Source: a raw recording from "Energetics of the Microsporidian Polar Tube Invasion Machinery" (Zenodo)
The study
The authors film live spores of the microsporidian Anncaliia algerae in a polar tube firing (germination) assay. The polar tube is the parasite's invasion apparatus. The medium contains 0, 0.5, 1, 2, 3 or 4% methylcellulose, a thickener that raises viscosity; 0% is the control.

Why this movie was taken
It is one of many single-spore clips collected so that the assay can be compared across viscosities. It has one greyscale channel of high-speed transmitted light (exact contrast method uncertain) and no fluorescent marker; brightness reflects refraction and focus. Single panel, 36.9 by 43.6 µm, 0.1524 µm per pixel; 201 frames, 7.59 ms apart (about 132 per second), 0 to 1.52 s. Time 0 is only the clip start; the germination trigger, its timing and the temperature are unknown. The authors cropped the clip in space and time around one spore, but other spores and their tubes may be in view, and the target is not marked. All frames are kept, with light smoothing and a fixed contrast curve that boosts faint detail; anything out of focus or outside the crop may be missed.

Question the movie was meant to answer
What, if anything, do the spores and any polar tubes do in 1% methylcellulose, and with what timing, speed and extent?

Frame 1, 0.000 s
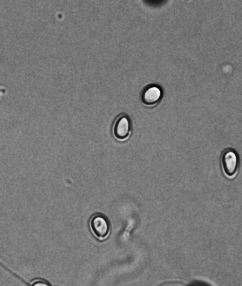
Anncaliia algerae survives outside its host as a thick-walled spore built around a single-use invasion device. In microsporidia generally, the polar tube lies coiled inside the spore, attached to an anchoring disc at the apical end, beside the sporoplasm (the infectious cell contents) and a posterior vacuole. When germination is triggered, pressure is thought to build as water enters. The wall ruptures at the apex, the tube shoots out, probably by turning inside out, and the cargo passes through it, ideally into a host cell. Methylcellulose loads this machine by raising the drag on the emerging tube, so speed, length and cargo delivery in 1% can be compared with the other viscosities.

Four whole spores, each about 3 by 4 µm, still look loaded: their interiors are strongly refractile inside dark outlines, and none has a visible tube. The lower spore's outline has a small bright gap at its tapered pole, and one of the two central spores has a similar gap, so a gap alone does not show that a wall is opening. The small dark spots inside the lower spore and the one farthest right could be vacuole or other internal structure; contrast alone cannot tell. A thin straight filament runs to a fifth spore cut by the lower edge, probably a tube fired before the clip began. The blurred, winding material beside the lower spore may be another tube out of focus, though its origin is unclear. Which spore will fire, if any, cannot yet be told.

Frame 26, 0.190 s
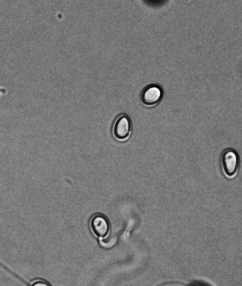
The lower spore has begun to germinate, pushing its polar tube out through the pole facing the lower edge, which is therefore its apex. A small bright bud projects from that pole by 0.091 s. It lengthens to roughly 1-1.5 µm by 0.129 s, then to about 4 µm as a hook curving back beside the spore by 0.190 s. Most of this growth comes late, so extension seems to be accelerating, although tube leaving the focal plane would be missed. The bud emerges at the bright gap already present in the outline at the start. That gap does not date the wall opening, because an unfired neighbour keeps a similar one.

Stored pressure is probably driving tube eversion, while the curve may reflect coiled packing, drag or contact with a surface. The spore body has barely changed size and remains refractile, so most contents are probably still inside. Its internal dark structure has changed from a ring to an oblique bar, perhaps as the contents rearrange. The other whole spores remain unfired.

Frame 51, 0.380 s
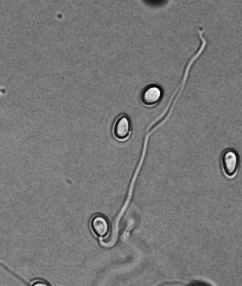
The polar tube has shot out from about 4 µm to nearly 40 µm, so most of the visible discharge happened in under 0.2 s. Extension sped up to roughly 300 µm/s between 0.25 and 0.32 s, then fell to about 140 and then below 100 µm/s. The hook and later bends stay put while only the tip advances, which supports eversion: new tube is added at the tip, so the laid-down shaft need not slide through the viscous medium. The slowing may reflect falling pressure, growing resistance or tube nearly run out, though a tip bending out of focus would also look slower.

The tip has sharply kinked and carries a small dark spot, but no sporoplasm droplet is evident. Inside the spore, the dark bar has given way to a paler ring, probably as coils unload or the vacuole shifts, while the wall keeps its shape. The blurred material is unchanged and therefore probably separate. The neighbours remain unfired.

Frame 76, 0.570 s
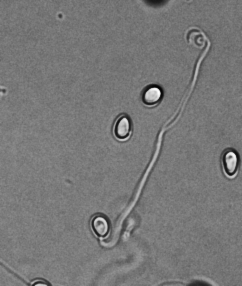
The polar tube has nearly finished its fast forward advance, and its distal end is now buckling instead of penetrating further. Beyond the last sharp bend, the tip zigzags, still gains a few micrometres by about 0.47 s, then folds back and curls into a loop by 0.570 s. Any remaining eversion is much slower than the main discharge. Probably the driving pressure can no longer push a thin, unsupported tip straight through the viscous medium, though the loop may also hide length lying out of focus.

The shaft, which held still during the main discharge, now swings: its middle bend has moved about 2.5 µm sideways and toward the tip, while the spore and basal hook stay in place. The tube may be straightening under internal pressure or relaxing elastically. Because this comes after the fast discharge, it does not weaken the earlier sign of eversion, when the bends stayed put and only the tip advanced.

The spore keeps its size and internal ring. No sporoplasm droplet is distinguishable at the curled end, so cargo delivery remains unproven. The neighbours stay unfired.

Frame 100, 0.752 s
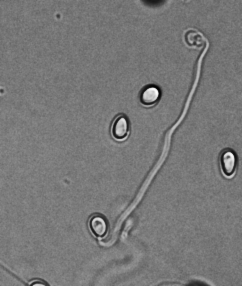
The polar tube has ended its fast advance and is now broadening as it settles into shape. Its last sharp bend stays within about 0.8 µm of its place relative to the unfired spores, while the end beyond it curls from an open hook into a nearly closed ring about 2.5-3 µm across. The hook's free end gains about 1 µm as the ring closes, so slow extension may be continuing there, although uncoiling through focus could look the same.

The mid-shaft bend keeps shifting sideways, by about 1.5 µm relative to the neighbouring spores, and becomes less sharp. This slow straightening probably reflects internal pressure or the wall's elasticity working against viscous drag. Meanwhile the spore-side half of the shaft broadens, its apparent width rising from about 0.9-1.2 to 1.2-1.5 µm, while the basal hook does not change. Just beyond the bend, the shaft goes from two faint edges to one distinct line, so part of the tube is also tilting through focus. Polar tubes are elastic and have been reported to widen up to 0.6 µm for cargo [PMC10468886], so filling could contribute to the broadening, but defocus must account for much of the apparent width.

The germinated spore keeps its size and some refractile content, with its internal dark mark reshaped, so it is not visibly empty. Small dark features inside the terminal ring could be overlapping tube or emerging sporoplasm; delivery remains unproven. The neighbours remain loaded.

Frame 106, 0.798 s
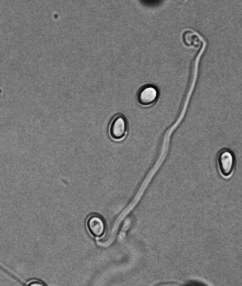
The discharged polar tube is gaining no measurable length over these 46 ms, but its shaft keeps broadening. All the spores, fired and unfired, drift together by about 0.3 µm, and the tube's hook, last sharp bend and terminal ring go with them, so this is bulk flow or stage motion rather than tube activity. Only the mid-shaft lags that drift, by roughly 0.2 µm. That is close to the measurement limit, but it fits the slow shape change continuing as elastic or pressure forces act against viscous drag.

The broadening now reaches the tipward half: the arm beyond the mid-shaft bend goes from about 0.9-1.1 to 1.0-1.3 µm in apparent width, while the spore-side half is already near 1.3-1.6 µm. Cargo or fluid filling the tube would widen it in this order, spore side first, but the tube lifting out of focus could do the same, and no discrete bulge is visible. The terminal ring stays about the same size, and no droplet grows there, so release has not begun in view. The germinated spore's internal mark looks paler and more central, possibly contents still shifting, while its wall keeps its shape. The neighbours remain unfired.

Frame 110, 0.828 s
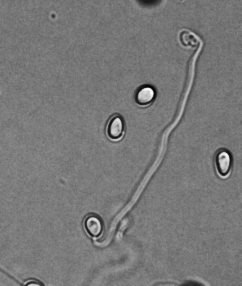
The discharged polar tube adds no measurable length over these 30 ms, while its tipward half goes on broadening. Its basal hook, last sharp bend and terminal ring all drift about 0.4 µm together with every spore, again pointing to bulk or stage motion. The mid-shaft bend follows that drift to within about 0.1-0.2 µm, below what can be trusted over so short a time, so neither straightening nor bowing can be claimed here.

The whole arm between the mid-shaft and last sharp bends is broader and softer, up by about 0.1 µm to an apparent 1.1-1.2 µm, and the spore-side half is wider still. Cargo filling the arm evenly would widen it without a discrete bulge, so the absence of a bulge does not exclude cargo inside. A small tilt or focus change could also broaden it. The terminal ring has not enlarged, and the germinated spore keeps its size and internal mark, so sporoplasm delivery remains unproven. The other whole spores stay unfired.

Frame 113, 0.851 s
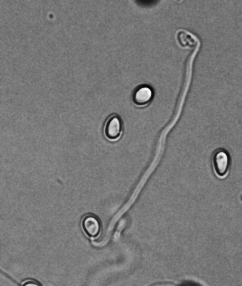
The discharged polar tube adds no measurable length over these 23 ms. Its basal hook, mid-shaft bend, last sharp bend and terminal ring all shift by about 0.35-0.45 µm in the same direction as the fired and unfired spores. The differences between them, about 0.1 µm, are too small to count as tube movement. The mid-shaft bend has again kept pace with the spores, so any change in the shaft's curve is too slow to detect over so short a time.

The arm before the last sharp bend looks soft and double-edged, and its apparent width creeps up to about 1.15-1.3 µm, roughly a third more than at 0.75 s. The tube may be filling evenly with cargo or lying slightly out of focus; no bulge moves along it and the terminal ring does not enlarge, so nothing is emerging yet. The germinated spore keeps its size and internal mark, and the other whole spores remain unfired.

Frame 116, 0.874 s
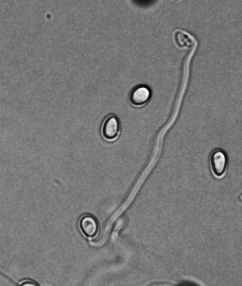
The discharged polar tube is still at rest, with no measurable new length over these 23 ms. Its basal hook, mid-shaft bend, last sharp bend and terminal ring move together with every spore by about 0.35-0.45 µm. The blurred material beside the fired spore and the strongly defocused bodies at the field edges shift by a similar amount. Because objects at apparently different depths share this motion, stage or whole-chamber movement is more likely than a local flow dragging on the tube.

The mid-shaft bend keeps its shape, although very slow change would not show over so short a time. The tipward arm's broadening has levelled off at an apparent width near 1.3 µm. If that width reflects filling, the arm may now be evenly loaded, but focus could also explain it. No bulge travels along the shaft and the terminal ring has not enlarged, so no sporoplasm is emerging. The germinated spore retains its size and internal mark, so it is not visibly emptying, and the other whole spores remain unfired.

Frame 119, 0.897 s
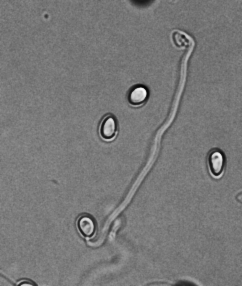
The discharged polar tube stays at rest over these 23 ms, with no measurable new length. Its basal hook, mid-shaft bend, last sharp bend and terminal ring all shift about 0.35-0.4 µm with the fired and unfired spores. The shared drift therefore continues at roughly 16 µm/s and leaves the tube's shape unchanged, so neither further eversion nor elastic change is detectable.

The shaft between the mid-shaft and last sharp bends looks slightly more double-edged, but its width hardly changes and no widening travels along it. An evenly filled tube and a tube slightly out of focus would look alike here. The terminal ring keeps its size and small dark features, so cargo release is still not evident. Inside the germinated spore the dark mark is a little more distinct, a change too small to separate from focus; the spore keeps its size and is not visibly emptying. The other whole spores remain unfired.

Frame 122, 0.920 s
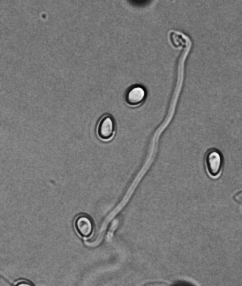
The discharged polar tube remains essentially at rest over these 23 ms and adds no measurable length. The basal hook and mid-shaft bend drift about 0.4 µm with all the spores, fired and unfired. The last sharp bend and terminal ring travel perhaps 0.1-0.2 µm farther the same way. That excess is near the measurement limit, but if real it would be a slight sideways swing of the distal shaft. Residual elastic relaxation or weak local flow could cause this without further eversion, since the spore-side shaft keeps its shape.

The shaft stays evenly double-edged past the mid-shaft bend, with no bulge moving along it, and the ring neither enlarges nor loses its small dark features. Sporoplasm passage or release is therefore still not evident, though evenly spread or slow-moving cargo could escape notice. The germinated spore keeps its size, wall and internal mark, and the other whole spores remain unfired.

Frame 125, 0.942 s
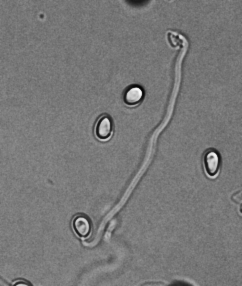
The discharged polar tube adds no measurable length over these 23 ms, so eversion still looks finished. The fired spore, basal hook and mid-shaft bend drift about 0.35-0.4 µm together with the unfired spores. The distal shaft and terminal ring again move about 0.1 µm farther the same way. Each excess is near the measurement limit, but a second one in the same direction modestly strengthens the case for a slow sideways swing of the distal arm. Probably the tube's elastic relaxation or weak local flow drives it, since the ring does not move away from the last sharp bend as renewed extension would require.

No bulge travels along the double-edged shaft, and the ring does not grow, so sporoplasm release remains unproven. The fired spore keeps its size and internal mark, and its neighbours stay loaded. The shared drift brings more of a pale, angular structure with a dark spot in at the field edge. It could be the end of another, previously discharged tube, but its origin lies outside the crop.

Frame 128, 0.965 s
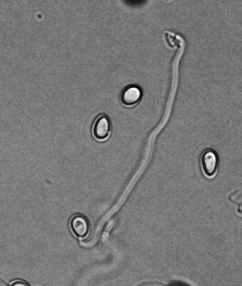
The discharged polar tube adds no measurable length over these 23 ms, though small changes are adding up. The fired spore, basal hook and unfired spores drift together by about 0.35 µm. The last sharp bend goes perhaps 0.1-0.2 µm farther, near the measurement limit, but this is the third small excess in the same direction, so a slow sideways swing of the distal arm is likely. Since 0.80 s the mid-shaft has also bowed outward by about 0.5 µm relative to the line joining its ends, too slowly to show in any one step. Internal pressure or filling lengthening a shaft held at both ends could bow it; elastic relaxation could too.

The shaft keeps an even, double-edged profile through the mid-shaft bend, with no bulge travelling along it. The terminal ring has narrowed from round to an oblong, pointed outline over the same period, probably as the coil turns edge-on. No droplet appears, so sporoplasm release is still not evident. The fired spore retains its size and internal mark, while its whole neighbours remain loaded. The structure drifting in at the field edge now shows a more lobed, folded outline, which fits a curled tube end but does not reveal its source.

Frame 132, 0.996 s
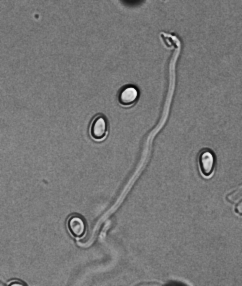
The discharged polar tube is changing shape at its coiled end and along its shaft. The fired spore, basal hook and unfired spores drift together by about 0.42 µm, but the shaft does not simply follow: its middle bows outward by a further 0.2-0.3 µm, a larger step than before. The last sharp bend also moves roughly 0.2 µm relative to the spores. A shaft held at the spore and at its coiled end would bow like this if it lengthened slightly, probably under internal pressure or filling; elastic relaxation is less likely because the curve is increasing.

The ring looks flatter and more angular, as if the coil is turning edge-on, and from about 0.98 s a small dark spot appears on its outer side, away from the spore. It may be a loop tilting into view or the tube's own free end growing out of the coil.

The double-edged shaft shows no travelling bulge and no droplet grows at the ring, so cargo delivery remains unproven. The fired spore keeps its size, its internal mark only slightly paler, and its whole neighbours stay loaded. More of the folded structure at the field edge has drifted in, including a small rounded body whose origin remains unclear.

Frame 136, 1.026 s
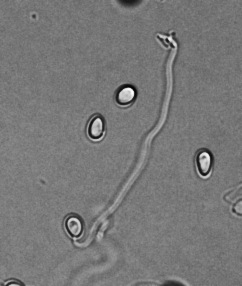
The shaft keeps bowing outward while the coiled end of the polar tube turns into an angular, pronged shape. Relative to the spores, which drift by about 0.42 µm, the middle of the shaft moves roughly 0.3 µm farther from the line joining its ends, while the basal hook stays fixed and the last sharp bend moves by less than about 0.2 µm. Slight lengthening of a filled or pressurised shaft between two held ends probably causes this.

One side of the flattened ring sharpens into a prong, which fits the coil rotating edge-on. On the opposite side the small dark spot becomes a distinct stub over successive frames. It could be tilting into view or a short length of newly everted tube; falling pressure is not needed to explain either change.

The shaft shows no travelling bulge, and no rounded droplet grows at the tip, so sporoplasm delivery remains unproven. The fired spore keeps its size and internal mark, and its whole neighbours stay loaded. The body entering at the field edge now looks rounded and pale beside folded, tube-like lines; it could be a spent spore or released sporoplasm from another discharge, but its source is unseen.

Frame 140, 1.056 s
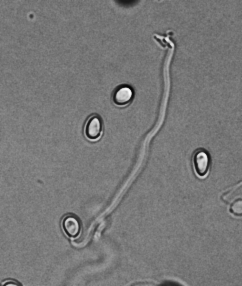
The shaft goes on bowing outward, while the change at the tip of the polar tube has slowed. The fired and unfired spores drift by about 0.4 µm; the pronged end keeps nearly the same outline and moves with them, but the middle of the shaft moves about 0.15-0.2 µm farther. One such step is near the measurement limit, yet it continues a trend of the same sign over several intervals, so the bowing is probably real. With the hook and last bend almost still, a shaft that is lengthening slightly under filling or pressure would bow this way. Slack from falling pressure is an alternative, but nothing here shows pressure falling.

The shaft remains broad and double-edged with no travelling bulge, no droplet grows at the tip, and the fired spore keeps its size and internal mark, so cargo delivery remains unproven. Its whole neighbours stay loaded. The body at the field edge now shows a thin outline and a weakly refractile interior beside tube-like folds, unlike the loaded spores. It could be released sporoplasm or a spent spore, and whether the folds connect to it is unclear.

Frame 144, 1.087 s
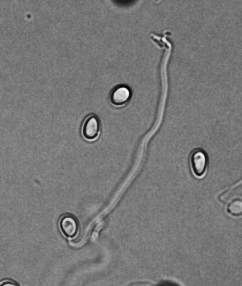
The polar tube is not fully at rest: its shaft continues to bow outward while its folded tip holds its outline. The basal hook, last sharp bend and main prong drift about 0.4 µm with the fired and unfired spores, to within about 0.1 µm. The middle of the shaft moves roughly 0.15-0.3 µm farther, extending the curve that has been building since about 0.97 s. The tube is therefore still under load, probably from contents or pressure lengthening it slightly between its held ends, rather than having spent its driving force.

The stub on the outer side of the tip lengthens a little, from a spot to a short bar about 0.9 µm long. It may be the tube's free end still everting slowly, or a fold tilting into focus.

The double-edged shaft carries no travelling bulge, no droplet forms at the tip, and the fired spore keeps its size and internal mark, so sporoplasm delivery remains unproven. Its whole neighbours stay loaded. The weakly refractile body at the field edge keeps its rounded outline, and its identity is still unclear.

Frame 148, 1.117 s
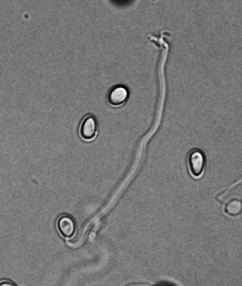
The polar tube's free end is slowly growing out of the coil while its shaft bows further. The fired spore, basal hook and unfired spores drift together by about 0.4 µm, and the last sharp bend follows to within 0.1 µm. Meanwhile the short stub at the tip becomes a clearer arch, its dark core lengthening from about 0.9 to 1.2 µm, and the mid-shaft moves another 0.15-0.3 µm away from the line joining its ends. Slow residual eversion at the tip, driven by a tube still under pressure, would explain both changes. Unfolding of a coiled tip, or a fold tilting into focus, could contribute to the arch but would not by itself bow the shaft.

No bulge travels along the shaft, no droplet forms at the tip, and the fired spore keeps its size and internal mark, so sporoplasm delivery remains unproven. The neighbours stay loaded. The pale body at the field edge keeps its outline beside the folds, its identity unresolved.

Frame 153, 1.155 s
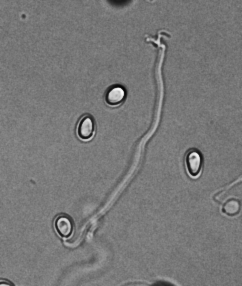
The polar tube's free end keeps extending slowly from the folded tip, and the shaft reaches a stronger outward bow. The arch's dark core grows from about 1.2 to 1.65 µm in these 38 ms, roughly 12 µm/s, more than twenty times slower than the main discharge. The fired and unfired spores drift together by about 0.4 µm and the last sharp bend keeps pace, but the middle of the shaft moves 0.2-0.35 µm farther, so its bow has grown by about 1.1 µm since 0.965 s. Residual eversion in a tube still under internal load probably drives both, although unfolding of the coil could add to the arch. The opposite prong dips about 0.3 µm toward the spore, so the tip is also turning.

The arm beyond the mid-shaft bend looks slightly thinner and more sinuous, a change near the resolution limit that a focus shift could mimic. No bulge travels along the shaft, no droplet grows at the tip, and the fired spore keeps its size and internal mark, so sporoplasm delivery remains unproven. The other whole spores stay loaded, and the pale body at the field edge keeps its rounded form.

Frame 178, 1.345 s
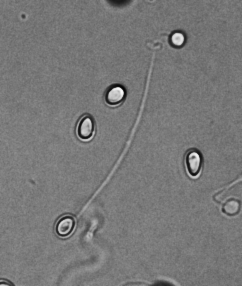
The sporoplasm has now left the polar tube, giving the first clear sign of cargo delivery, though into open medium. The tip's arch first lengthens a little more, to about 2 µm by 1.178 s. A refractile bead then appears at its end by 1.186 s, which makes the arch the tube's true distal end. The bead grows into a two-lobed mass by 1.246 s and rounds up by about 1.27 s into a droplet nearly 3 µm across that enlarges little more. Release thus takes about 0.1 s and comes roughly 0.7 s after the last fast forward gain. Surface or membrane tension probably rounds the droplet.

As cargo exits, the shaft's outward bow stops growing and reverses, and the broad shaft thins to a faint line, most abruptly between 1.246 and 1.284 s, then straightens and shortens from about 36 to 28 µm. The tip moves little; instead the fired spore pivots until its apex faces the tube, pulling out the basal hook. Elastic recoil of an emptied wall probably drives this; in another microsporidian, cargo-filled tubes are wider than empty ones [PMC10931468]. The broad, double-edged, bowed shaft before release was therefore probably filled with cargo.

The fired spore keeps its outline and some refractile content. Its neighbours remain unfired.

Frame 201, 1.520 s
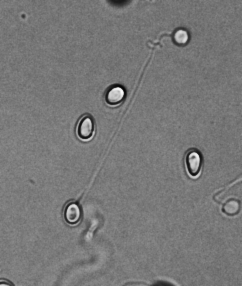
The emptied polar tube keeps recoiling after delivery and now hauls its own spore toward the tip. The shaft first loses its bow and is nearly straight by about 1.41 s, while the fired spore turns in place. The spore then stays put until 1.482 s, jumps about 1.5 µm along the tube within 15 ms (roughly 100 µm/s), and creeps another 0.7 µm at about 30 µm/s by 1.520 s; shaft length falls from about 28 to 26 µm. The unfired neighbours stay still, so this is not drift. The spore loses focus for one frame as it moves, so elastic tension probably freed it suddenly from the surface after adhesion had held it. The tube is still attached at its apex.

The shaft fades, then shows two faint edges although it has emptied; double edges alone are therefore weak evidence of cargo, and part of the fading may be focus.

The sporoplasm droplet does not grow, stays tethered by the tip's arch and moves about 0.7 µm outward. It pales, from focus or diluting contents, and now resembles the body at the field edge, making released sporoplasm likelier there. The fired spore retains refractile content; its neighbours remain unfired.

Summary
A microsporidian spore stores a coiled polar tube and its infectious sporoplasm. It is thought to fire under osmotic pressure by everting the tube and pushing the cargo through it. Here one of four whole spores fired. Its apical bud was visible by 0.091 s, and the tube reached about 4 µm at 0.190 s and nearly 40 µm by 0.380 s. Extension then slowed, gained a few micrometres by about 0.47 s, and ended with the tip curled.

From about 0.5 to 1.18 s the tube barely advanced, but it was not idle. Its shaft broadened, first on the spore side and then toward the tip, bowed outward by more than a micrometre between 0.97 and 1.18 s, and its free end grew slowly out of the coil as a 2 µm arch at roughly 10 µm/s. A tube filling with cargo under pressure is the likeliest reading, although focus adds to the broadening. Between 1.186 and 1.284 s the sporoplasm emerged from the arch as a droplet nearly 3 µm across. The shaft then thinned, straightened and shortened from about 36 to 26 µm by 1.520 s, turning its spore and pulling it along. The other three never fired.

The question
The movie answers clearly for this one spore. In 1% methylcellulose it can extend a tube of about 40 µm within roughly 0.4 s of the first visible bud, peaking near 300 µm/s between 0.25 and 0.32 s, and still deliver sporoplasm about 0.7 s after fast elongation ends. That speed matches the up to 300 µm/s reported for this species [PMC10468886]. The 0.190, 0.380, 0.570 and 1.186-1.284 s frames show this, and the 0.000, 0.798 and 1.520 s frames show the before, broadened and emptied states.

It answers only partly for the condition. Germination may have begun before the clip, the coiled tip and defocus make total length uncertain, and one spore cannot show what methylcellulose changes. A 0% control spore and two other 1% spores in the archive also fire, pause and release a droplet, so the sequence itself does not depend on the thickener.

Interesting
1. *Cargo pause.* Sporoplasm emerged about 0.7 s after fast extension. A static phase before cargo emergence is typical of polar tube firing [PMC10931468], and comparable pauses of about 0.7-1.1 s occur in the other spores, including one whose tip never coiled. A kinked tip is therefore not needed to explain it. Cargo transit and slow eversion of the last micrometres may set the delay, since the free end also creeps forward before release in those clips. Labelled nuclei or membrane, timed against tip growth, would test this.

2. *Recoil.* The tube shortened by roughly a quarter and moved its spore about 2.2 µm, most of it in one 15 ms jump. Its wall may be stretched by pressure and cargo, then recoil. Another 1% spore in the archive is also dragged along its tube after release, and shortening on sporoplasm release is known [PMC10468886]. I am confident of the shortening, less so of elasticity, since some tube could tilt out of plane. Three-dimensional imaging and pulling tests on emptied tubes would help.

3. *Spore not visibly empty.* The fired spore kept its outline and refractile material after delivery. In another microsporidian the posterior vacuole and plasma membrane stay behind in the spore coat [PMC10865828], so an expanded vacuole or water may fill the space here. The appearance is clear, its content unknown. Vacuole and cytoplasm dyes, with volume measured during firing, could identify it.

